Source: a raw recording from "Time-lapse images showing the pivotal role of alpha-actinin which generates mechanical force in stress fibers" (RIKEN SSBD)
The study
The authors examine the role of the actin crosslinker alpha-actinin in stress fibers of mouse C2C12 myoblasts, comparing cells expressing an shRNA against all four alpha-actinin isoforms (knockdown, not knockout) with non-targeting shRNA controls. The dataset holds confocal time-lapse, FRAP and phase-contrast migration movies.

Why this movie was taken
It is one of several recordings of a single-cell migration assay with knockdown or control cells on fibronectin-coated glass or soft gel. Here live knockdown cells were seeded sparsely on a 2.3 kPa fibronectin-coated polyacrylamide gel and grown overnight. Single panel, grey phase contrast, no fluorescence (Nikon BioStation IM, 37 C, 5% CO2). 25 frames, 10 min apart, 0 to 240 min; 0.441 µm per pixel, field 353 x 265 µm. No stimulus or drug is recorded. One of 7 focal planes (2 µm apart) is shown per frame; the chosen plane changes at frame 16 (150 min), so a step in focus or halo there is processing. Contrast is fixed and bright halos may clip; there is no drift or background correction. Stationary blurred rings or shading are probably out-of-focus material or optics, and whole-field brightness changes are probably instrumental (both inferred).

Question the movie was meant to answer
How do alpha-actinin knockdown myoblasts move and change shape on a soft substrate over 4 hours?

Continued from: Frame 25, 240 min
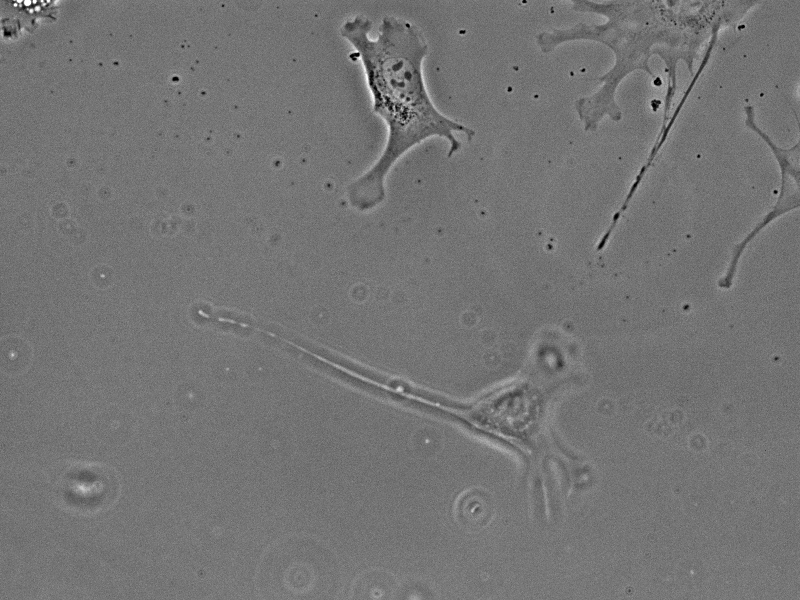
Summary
The cell crawls by pushing out actin-rich lamellae, gripping fibronectin and, probably through myosin II, pulling its body forward against adhesions that let go unevenly. From 0 to 50 min the mother's nucleus moved about 37 µm while her rear thinned into a long tail. By 50 min her nucleoli had mostly faded, suggesting prophase, and at 60-70 min she withdrew her front and rounded but kept her tail. A cleft split her into two bodies by 80 min, and both respread, so division is very likely although chromosomes were never resolved. The daughters stayed in contact until about 130 min and had parted by 140 min. They then migrated apart, reaching about 150 µm between bodies. One became a long crawler, her body moving about 70 µm between 170 and 240 min with a beaded tail still anchored. Her sister covered about half that. She released her tail by 200 min, then formed competing arms and nearly stalled. Protrusion, traction and rear release therefore all operate, but not always in balance.

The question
The movie answers this partly. Knockdown myoblasts move on soft gel at about 0.5-1.2 µm/min while crawling and keep changing shape. Broad lamellae narrow into forked arms (20-50 min), polarity appears and is lost (the sister, 170-240 min), and tails stretch while their tips slip only a few micrometres (the crawler, 170-240 min). The 50-130 min interval is mostly rounding, division and respreading, and the collapse of the front at 40-50 min may already belong to mitotic entry, so a four-hour average would mix these with migration. Non-targeting control cells on the same gel also carry long tails. One divided with its tail still attached, and two divisions took about 20 min from rounding to cleft, as here. These features therefore cannot be assigned to the knockdown from shape alone. One family cannot represent the population, and without many cells, a stiff substrate or a knockdown readout, whether speed, branching or tail retention depends on alpha-actinin stays open. Defocus also blurs the crawler's edges from 150 min.

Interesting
1. At 80 min the line between the two bodies lay only about 30° off the mother's long axis, but by 100 min roughly 60-70°. Cells normally divide near their interphase axis (PMC7521479), and daughters can respread along retraction fibers (PMC7614879). Here orientation may have been roughly kept through cleavage and then lost as the sister spread onto gel beside the old axis. Confidence is moderate for the turn and low for its cause. Film labelled spindles and retraction fibers in many knockdown and control cells.

2. The mother reached old specks at her front (50 min), and the tail-bearing daughter later spread back along the tail's line (140-150 min). Deposited membrane or matrix may guide cells. The overlap is clear, guidance is uncertain. The tail's own beads had gone by 170 min while nearby specks stayed, so beading does not always leave a trail. Test whether cells follow trails on fresh gel more often than chance.

3. Bright droplets around the sister's nucleus appeared by 160 min, were largest at 180 min and had almost vanished by 230 min. They may be macropinosomes taken up during ruffling after division. Confidence is moderate, since focus and lipid droplets are alternatives. Add fluorescent dextran and a lipid dye, and inhibit macropinocytosis.

